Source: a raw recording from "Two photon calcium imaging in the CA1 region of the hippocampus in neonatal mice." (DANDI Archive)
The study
The authors image hippocampal area CA1 by two-photon microscopy in awake, head-fixed mouse pups aged 5 to 12 days, usually while recording spontaneous movements, to relate the activity of pyramidal cells and interneurons to movement across age.

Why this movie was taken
It is one of many recordings of spontaneous activity and was not chosen for what it shows, so it may be uneventful. The pup is wild-type (SWISS), postnatal day 7, unanaesthetised; no stimulus is given. GCaMP6s, from a virus injected into the ventricle at P0, is expressed in both pyramidal cells and interneurons and brightens when calcium rises; no marker separates the two types. One grey panel shows the pyramidal cell layer, nominally 1 µm per pixel. The 216 frames cover 0 to 59.75 s, about 0.28 s apart, each averaging 3 raw frames (about 10.8 Hz), so fast changes are blurred. The authors corrected motion; edges are trimmed, smoothing is light, contrast is fixed, and the view may be rotated or mirrored. Movements can still shift the focal plane. Logged events: twitches at 0.0, 2.9, 5.6, 7.9, 11.2, 14.6, 19.7, 40.9, 42.8, 46.7, 49.4 and 52.1 s; long movements at 22.5-37.6 and 56.0-59.8 s.

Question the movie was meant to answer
How does the activity of CA1 neurons relate, if at all, to the pup's own movements at this age?

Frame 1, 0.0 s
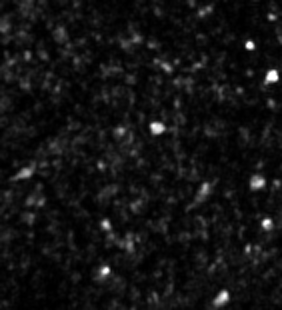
At postnatal day 7, this patch of CA1 is still wiring up: packed pyramidal neurons, excited by CA3 and entorhinal inputs, share the layer with scattered GABAergic interneurons whose inhibition of pyramidal cell bodies is immature. In other work on newborn rodents, hippocampal activity comes in intermittent bursts, and many follow twitches, probably because sensory feedback from the moving limb reaches the hippocampus through entorhinal cortex. Spikes open calcium channels, and GCaMP6s reports the calcium rise, climbing over a few hundred milliseconds and fading over a second or more, so a response should outlast the twitch that evoked it. The recording tests whether cells are recruited after movements, before them or independently.

Most of the layer now looks quiet: the pyramidal population gives only a faint, mottled signal, with no broad co-activation. About ten scattered cells stand out, mostly compact somata. Two dimmer ones, at mid-depth of the view on either side, have elongated bodies tapering into processes, a shape that suggests interneurons but does not prove it. One frame cannot separate recent firing from high resting calcium or heavy indicator expression. A twitch is logged at this instant, but the indicator has had no time to report its consequences, so this is only a provisional baseline.

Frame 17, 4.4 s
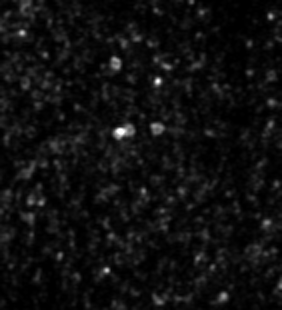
CA1 is firing sparsely and asynchronously, with one small set of active neurons giving way to another. Most cells that stood out at the start were carrying calcium from earlier spiking: the brightest, near the right edge, stays high to about 1.4 s, then drops to a faint ring, and both tapered cells fade too. This settles the earlier doubt for these cells, since expression level would not decay in seconds. The ring shape fits an indicator kept out of the nucleus.

The twitch at 0 s drew no broad response. The most intense new soma, left of centre, leads the 2.9 s twitch: it is faint at 2.2 s, more than doubles by 2.5 s and is near its peak by 2.8 s, while its neighbour climbs more slowly. Another cell on the right brightens again by 2.2 s. Given the indicator's lag, both were spiking before the logged movement, so feedback from it cannot have started them. Three more somata, at upper left and above the centre, light up at 3.6-3.9 s, 0.7-1.0 s after the twitch. Sensory feedback could have recruited these, but the scattered timing equally suits spontaneous firing.

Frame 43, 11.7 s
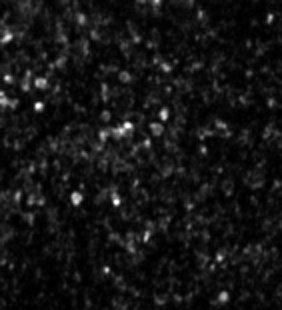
CA1 now shows its widest recruitment so far, following the 11.2 s twitch. Until then, different small sets of cells kept taking turns: a few lower-left somata by 5.6 s, three others in the lower half at 9.2 s that fade by 10.6 s, then a left-edge pair by 10.0-10.3 s and one soma that is intense by 10.6 s. By 11.7 s, some fifteen to twenty more cells have brightened, several clustered at upper left and others near the centre, while most of the layer stays dim. Steadily visible cells keep their positions, so these are probably real calcium rises; at 8.1 s, by contrast, they blur and dim, probably as the 7.9 s twitch shifts the focus.

Most of the group climbs within half a second of the twitch, which suits sensory feedback recruiting a scattered subset. However, two of its cells, at upper left and right of centre, are already climbing in the frame that spans the twitch, and those active at 10.6 s preceded it, so a spontaneous burst already building is also possible. The earlier twitches drew far fewer cells, so any coupling is variable.

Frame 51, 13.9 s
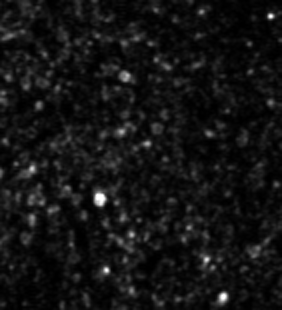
The burst that followed the 11.2 s twitch does not spread or sustain itself, and CA1 falls back to sparse firing. The upper-left cells and the bright lower-left soma fade together over about a second, while the central group dims more slowly. This looks like a brief shared volley, after which the cells largely stop spiking and clear their calcium. Bright cells at lower right and upper right stay strong, so a loss of focus does not explain the decline.

Different cells then take over. One lower-right soma brightens by 12.5 s. A previously inconspicuous soma left of centre becomes a ring at 13.6 s and fills intensely by 13.9 s, probably from a burst of spikes; a rounded cell above centre brightens alongside it, and a tapered cell at left lights up more weakly. These latest rises begin about two seconds after the last logged twitch and before the next, at 14.6 s, so they fit spontaneous firing better than twitch feedback, though an undetected movement remains possible.

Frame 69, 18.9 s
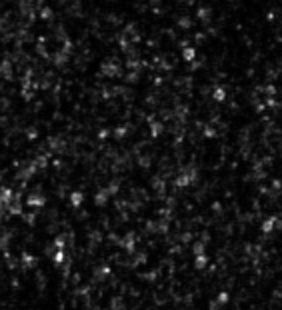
CA1 goes from near silence to another broad, scattered recruitment, this time ahead of a logged twitch. The intense soma left of centre stops firing and clears most of its calcium between 14.7 and 16.4 s. The 14.6 s twitch draws only a weak response: by 15.6 s that soma's neighbour and a few cells around the centre brighten modestly, then fade. By 18.1 s the layer is nearly dark apart from one small soma at left.

Within the next 0.8 s about a dozen cells rise together, mostly at lower left, with two ring-shaped somata at upper right and others toward the right edge. Landmark cells hold position but brighten slightly, so a small focal change may contribute; it would not easily explain so many new somata.

This rise comes 4.3 s after the last twitch and before the one at 19.7 s. It probably reflects internally generated or entorhinal drive, unless a movement went undetected, and weakens twitch feedback as the sole trigger.

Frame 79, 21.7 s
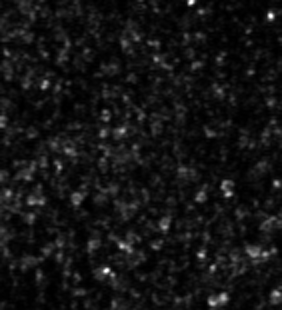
The recruitment that began before the 19.7 s twitch builds into the broadest CA1 burst so far, and the twitch seems to add only a small further set of cells. About forty cells are bright at 19.5-19.7 s, against about twenty-five at the 12 s peak, and roughly thirty of them rose in the second before the twitch. By 19.5 s the lower-left and upper-right somata are brighter and a previously dark soma right of centre is intense, so its spiking also began before the logged movement. This strengthens the case for spontaneous drive, or a movement the log missed.

A ring-shaped soma at right brightens as the twitch is logged, too early to assign to feedback. By 20.3 s a right-edge soma and one at the top edge are bright, which fits a sensory response but also the tail of the burst. Several lower-right structures vanish or change outline between 19.7 and 20.3 s, faster than GCaMP6s usually decays, so a focal shift probably contributes.

Most early cells then fade over about two seconds. The intense soma shrinks to a spot by 21.1 s, and a ring appears beside it at 21.7 s, perhaps a neighbour beginning to fire or another plane coming into focus.

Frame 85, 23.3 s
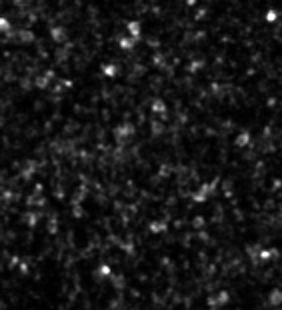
CA1 recruits two scattered groups around the start of the long movement at 22.5 s, and the first one leads it. Between 21.7 and 22.2 s some fifteen cells brighten, including two right of centre, a ring-shaped soma left of centre, a lower-left pair and an intense lower-right soma. Most are near their peak by 22.5 s and then fade over a second or so, as calcium clearance would produce. Their spiking began before the logged onset, so internal drive, or movement too early or small to log, must explain it.

The second group follows, in the order expected if feedback from the moving body drives it. At 22.8 s the cells blur, probably because the tissue shifts, which supports the logged time. By 23.1 s one soma in the upper left brightens strongly, and by 23.3 s a neighbouring pair, a cell at the left edge, two ring-shaped somata and a small lower-left pair have joined it. The stepwise rise in several of these cells, while landmark cells stay in place, favours spiking over refocusing alone.

A tapered cell right of centre also shows a process, perhaps an interneuron becoming active or a different plane coming into view.

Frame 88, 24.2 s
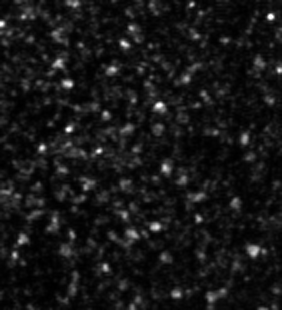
With the pup now moving, CA1 produces a burst at least as broad as the one at 19.5 s. Bright cells climb from about fifteen at 23.1 s to nearly fifty at 23.9 s, scattered over the whole view, and most of the rises fall 0.5-1.5 s after the logged onset of movement. That delay suits feedback from the moving body reaching CA1, although the smaller group that fired just before the movement means internally generated drive could also be continuing. Almost none of these cells took part at 19.5 s, so a largely different subset is recruited, or a neighbouring plane has come into view.

Cells change as calcium would: the ring-shaped soma above centre brightens steadily to 24.2 s, somata in the lower centre and lower right turn bright at 23.3-23.6 s, a few small cells at left follow by 24.2 s, and the upper-left soma active at 23.1 s already fades.

Refocusing contributes. The tapered cell right of centre loses its process by 23.6 s, the bright lower-right soma gives way within one frame to a larger one beside it, and the small bright lower-left soma dims stepwise, so the count of recruits is approximate.

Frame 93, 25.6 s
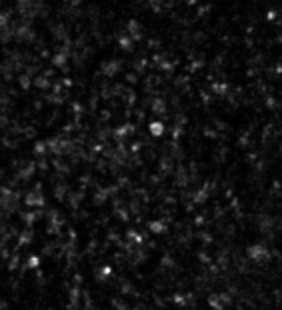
The burst subsides although the pup keeps moving. The cells that peaked at 23.9-24.2 s fade where they are over about two seconds, leaving about a dozen bright by 25.6 s. Tissue motion peaks around 24.5 s, smearing cells into parallel streaks, and accounts for part of the first drop; after it the decline is smooth and as slow as after earlier bursts, so most of these neurons have probably stopped spiking and are clearing calcium. The lower-right soma near the bottom edge turns diffuse, so the plane has probably shifted slightly too, and the dimming by itself does not show inhibition.

Against that decline, two somata probably fire. A round soma near the centre is a faint disc at 24.2 s and brightens progressively to 25.6 s, keeping its outline and place. Its climb over about a second suits accumulating calcium from repeated spikes better than a focal jump. A lower-left soma emerges at 24.5 s, peaks at 25.3 s and then dips slightly, also suggesting a short burst, though its appearance with the smear leaves refocusing possible.

These rises come two seconds or more into the movement, so ongoing feedback or spontaneous drive could explain them.

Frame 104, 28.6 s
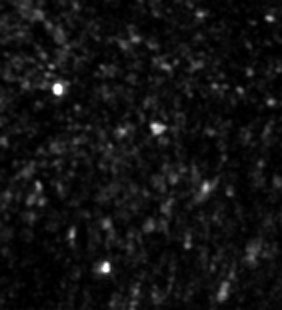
CA1 stays sparse as the long movement continues, with one intense new recruit and one small, brief group. A soma in the upper left is only a faint spot at 26.7 s, turns intense by 27.0-27.2 s and is still bright at 28.6 s. The central soma and the bright lower-left cell change little across that onset, so spiking explains it better than refocusing. At 27.5 s a ring-shaped cell below the centre and at least three other somata in the lower half rise together, peak at 27.8-28.3 s and fade by about 28.6 s, consistent with a small shared burst. The lower-left soma that peaked at 25.3 s fades over about a second, which supports the earlier reading of a short burst followed by calcium clearance.

The central soma stays bright but becomes triangular, so the plane is probably still drifting. The tapered cell right of centre returns with its processes from 26.7 s and brightens; refocusing, firing or both could explain this.

These recruits fire over four seconds after movement onset, so their onset gives no evidence of time-locked feedback.

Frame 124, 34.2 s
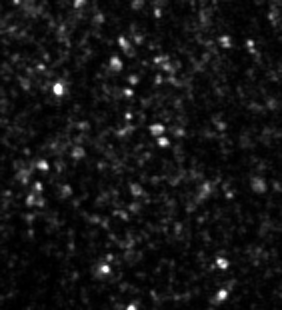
CA1 stays sparse for most of this stretch of movement, then a scattered group of some fifteen to twenty neurons probably fires together by 34.2 s. A small cluster beside the bright lower-left soma lights up at 29.5 s and fades by 32.2 s, consistent with a brief local burst. A pair above the centre brightens at 32.5-32.8 s and a lower-right soma at 33.1 s, and by 34.2 s many more somata have joined them, mainly in the upper centre and at left.

Refocusing contributes: by 34.2 s the tapered cell dims, the central soma flattens and the lower-right soma near the bottom edge shrinks. However, the first two also changed this way at 30.6 s, without this many bright cells, so a shift in plane alone probably does not explain the group. It arises over ten seconds into the movement, which fits ongoing feedback or internal drive.

The upper-left soma stays intense for seven seconds, longer than a single burst of spikes would last: it either keeps spiking or has high baseline fluorescence and moved into focus.

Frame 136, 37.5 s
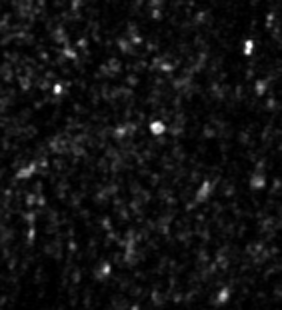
The scattered group that brightened at 34.2 s behaves like a short shared burst: CA1 recruits a few more cells by 34.7 s, including one in the lower centre, then returns to sparse activity while the pup is still moving. The soma just below the central one dims progressively from 34.7 to 37.0 s while its neighbour stays bright, as expected if it stopped spiking and cleared its calcium. This supports real firing in at least part of the group.

Other changes are less secure. Tissue motion smears cells at 34.7 s, and by 35.3 s the tapered cell has regained its elongated form and a bottom-edge soma has vanished, so the plane has probably shifted again. The upper-right soma turns from paired spots into a compact bright body for about two seconds, then splits again, perhaps from refocusing as much as firing. A right-edge soma brightens by 36.4 s and then weakens, possibly a brief burst.

The burst subsides well before the movement ends, so sustained movement does not keep these cells active.

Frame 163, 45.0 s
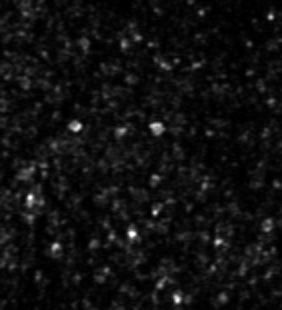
CA1 recruits a scattered group of neurons soon after the long movement ends at 37.6 s. By 38.9 s, about half a dozen somata, from upper left to lower right, have brightened while the central and tapered cells keep their shape, which favours spiking over refocusing. By 40.0 s a few more have joined, including one at the bottom edge. Delayed feedback from the movement's end or spontaneous drive could explain this; no twitch is logged until 40.9 s. The long-active upper-left soma fades meanwhile, suggesting its brightness was sustained firing rather than baseline expression.

Around the 40.9 s twitch, most of this group dims. The bottom-edge soma instead intensifies through 42.5 s, but its rise began beforehand. A rounded lower-left soma is new by 42.5 s, a possible late response. The 42.8 s twitch draws no broad recruitment by 43.9 s.

By 45.0 s another scattered set appears, including somata left of centre and in the lower half. The lower-right soma near the bottom edge and the tapered cell fade gradually from about 41-42 s to 44-45 s without a matching jump in the cells around them, so declining calcium, or at most a slow drift in depth, explains this better than a sudden change of plane.

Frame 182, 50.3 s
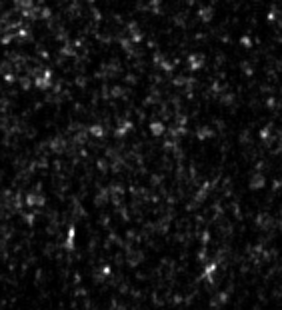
CA1 keeps handing activity between small groups of neurons, and twitches are followed by recruitment without clearly starting all of it. The soma left of centre clears most of its calcium by 46.7 s. One upper-left soma is already intense as the 46.7 s twitch is logged, too early for that indicator response to be twitch feedback. By 47.8 s a neighbour and somata at upper right and lower right have joined it, as feedback could produce; two more upper-left somata light up by 48.6 s, a weaker match. The first pair then fades, partly through blur around the 49.4 s twitch.

By 50.3 s about ten scattered cells are bright, a possible second response. The tapered cell's process is faintly visible again, through slight refocusing or renewed calcium. A narrow lower-left cell brightens further, but was visible by 48.6 s. A lower-right cell was already bright by 48.9-49.2 s, before the twitch, so feedback did not start it; its radiating processes, now visible, suggest an interneuron without proving it.

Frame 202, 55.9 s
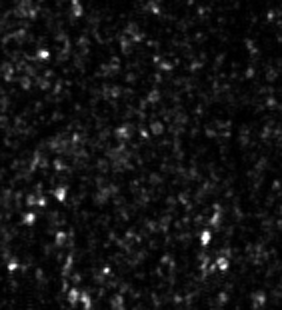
CA1 twice recruits a scattered group shortly ahead of a logged movement. The first rises at 51.7-52.0 s, just before the 52.1 s twitch: about nine cells, including a ring-shaped soma and its neighbour at upper left and others near the centre and to the right. They brighten while landmark cells hold still, too early to be feedback from that twitch, and few cells rise in the second after it. Three lower-left somata climb at 53.1-53.4 s, a second or more later and rather late for direct feedback; two of them dim by 55.0 s, consistent with a short burst.

The second group, of ten to fifteen neurons, rises from a dim layer at 55.0 s, before the long movement logged at 56.0 s. Somata at lower left, lower right, the bottom edge and upper left brighten at 55.3-55.9 s. Two of them, at lower left and lower right, were already faintly visible and brighten in place, which favours spiking. This drive preceded the logged onset by up to 0.7 s, as internal drive or movement too early or small to log could explain. Tissue motion may still add some apparent recruits.

The narrow lower-left cell fades gradually from 50.3 s, as expected of calcium clearance, whereas the lower-right cell loses its processes by 51.1 s, so refocusing probably contributed to its earlier appearance.

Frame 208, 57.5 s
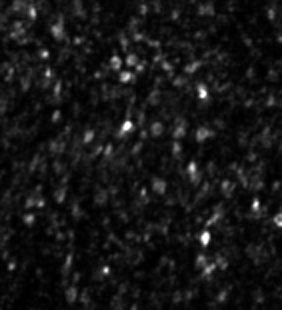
CA1 hands activity from the group that fired just before the movement to a new, mostly central group, now that the pup is moving. The lower-left somata lose most of their signal by 57.5 s while the small steady soma in the lower half stays bright, consistent with a short volley followed by calcium clearance. Three somata above centre rise in steps from about 56.7 s. A soma left of centre turns intense at 57.2 s, and others to its right and near the right edge join by 57.5 s. These rises come 0.7-1.5 s after the logged onset, as sensory feedback could produce, although internal drive remains possible.

Tissue motion complicates the count. At 56.4 s the bright lower-right soma is replaced by an elongated profile, then returns. The intense soma shifts outline and shows a process, while the bright spot beside it vanishes, so refocusing probably contributes there. The ring-shaped central cell keeps its place, which makes the stepwise trio the safest evidence of firing.

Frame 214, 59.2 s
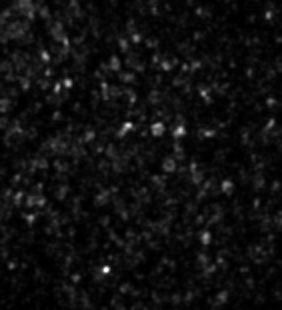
CA1 lets the recruitment that followed movement onset die away, and the layer is sparse again while the pup keeps moving. The trio above centre fades steadily from 57.8 s while the small steady soma in the lower half stays bright, as expected of a short volley followed by calcium clearance, supporting the earlier reading of real firing.

A few cells join late. By 58.1 s a soma at right below centre and a compact upper-left soma are bright, but both appear abruptly, so refocusing may contribute. The ring-shaped central cell and its right-hand neighbour are stronger: they brighten in place by 58.4-58.6 s and stay visible as surrounding cells dim, probably from new spiking. They rise about two seconds into the movement, which fits ongoing feedback or internal drive.

From 58.6 s the lower-right soma dims abruptly, losing its adjoining process, and the right-edge ring disappears, so a changed plane probably exaggerates the return to quiet.

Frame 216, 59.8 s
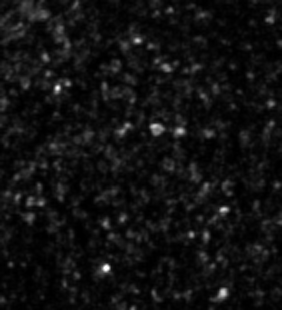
The pup is still moving as the recording ends, and CA1 shows no broad new recruitment. The ring-shaped central cell brightens slightly and keeps its place while much of the field smears with tissue motion at 59.5 s, and its right-hand neighbour stays bright, which supports continued spiking or slow calcium clearance in these two. The lower-right soma near the bottom edge, bright on and off since the start, goes from faint to bright by 59.8 s, through a new burst or its return to focus. Another lower-right soma and a few small spots in the lower half appear abruptly after the smear, while the filled soma at right below centre opens into a dim ring, so these changes probably reflect refocusing.

Over the minute, changing groups of neurons, from a few cells to forty or fifty, fired before, after and between logged movements. Some recruitment fits sensory feedback, most clearly just after the long movements began, but the rises before 19.7, 22.5, 52.1 and 56.0 s suggest internal drive or unlogged movement. One minute with a shifting plane cannot establish coupling or movement-related inhibition.

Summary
At postnatal day 7, CA1 neurons mostly fire sparsely, in small groups that take turns, with a few broader bursts. CA3 and entorhinal inputs probably drive them, while inhibition of pyramidal cell bodies is still immature. Spiking lets calcium in, so GCaMP6s shows each group brightening within a second and usually fading over the next one or two.

Cells already loaded with calcium at 0.0 s faded by about 4 s. Some fifteen to twenty scattered cells brightened around and just after the 11.2 s twitch. Two bursts were broadest: about forty cells were bright at 19.5-19.7 s, after near silence and mostly ahead of the twitch, and nearly fifty at 23.9 s, about a second into the long movement; few cells clearly took part in both. A smaller group rose at 21.7-22.2 s, just before that movement. The burst then faded while the pup kept moving, leaving sparse activity, one upper-left soma intense from 27.0 s, and another shared burst at 34.2 s. Further groups followed at 38.9-40.0, 47.8-50.3, 51.7-52.0, 55.3-55.9 and 56.7-57.8 s, before sparse activity returned by 59.2 s. The layer never fired as a whole. Focal shifts changed which cells were visible, especially during movement, so counts are approximate.

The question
The movie answers this only partly. Some recruitment follows movement with a delay that sensory feedback could produce: most cells at 11.7 s, the broad burst 0.5-1.5 s after the long movement began at 22.5 s, and the stepwise trio above centre from 56.7 s. The link is inconsistent, however. The twitches at 0, 14.6 and 42.8 s drew little or no response, and cells rose at 2.5, 18.3-19.5, 21.7-22.2, 51.7-52.0 and 55.3-55.9 s, before the next logged movement, pointing to internal drive or unlogged movement. Pooled over the thirteen movement onsets after time zero, calcium rises in the following second exceed chance by about a quarter, but not reliably (p about 0.08), and the preceding second is raised nearly as much. Two other P7 pups of the same study also show broad rises that begin seconds before a logged twitch. Activity also subsided while movement continued, by 25.6, 37.5 and 59.2 s, although calcium rises were no rarer during long movements than outside them. Movement is therefore neither necessary nor sufficient as logged; a probabilistic influence remains possible. With twelve twitches, slow indicator and a shifting plane, neither coupling nor movement-related inhibition can be established.

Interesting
1. A few somata stay bright far longer than the usual one-to-two-second transients. One in the upper left is intense from about 27 to 37 s, fades by about 40 s, and a soma at apparently the same place is bright again at 59.8 s; the central soma brightens from 24.5 s and stays bright to about 44 s. They could fire in prolonged trains, perhaps as interneurons or early-maturing cells. Confidence is moderate for long activity, low for identity. Targeted electrical recording with an interneuron marker would test this.

2. A small lower-left soma is visible almost throughout, but its brightness swings slowly, falling to about a third of its peak near 5-8 s and 43-47 s and staying highest from 27 to 36 s. The tapered cell at right follows a similar slow course, and the lower-right soma partly does. Slow changes in firing would explain this, but so would a drift in depth. A calcium-insensitive second label and cell-attached recording would separate these.

3. Neighbouring somata sometimes brighten together, as at lower left at 18.9 and 29.5 s. Shared input, gap junctions or common lineage could explain this. Confidence is low: across the whole minute, cells about 10-35 µm apart rise together no more often than shuffled times predict, and refocusing and light from adjacent cells mimic it. Volumetric imaging, then gap-junction block or clonal labelling, would test it.

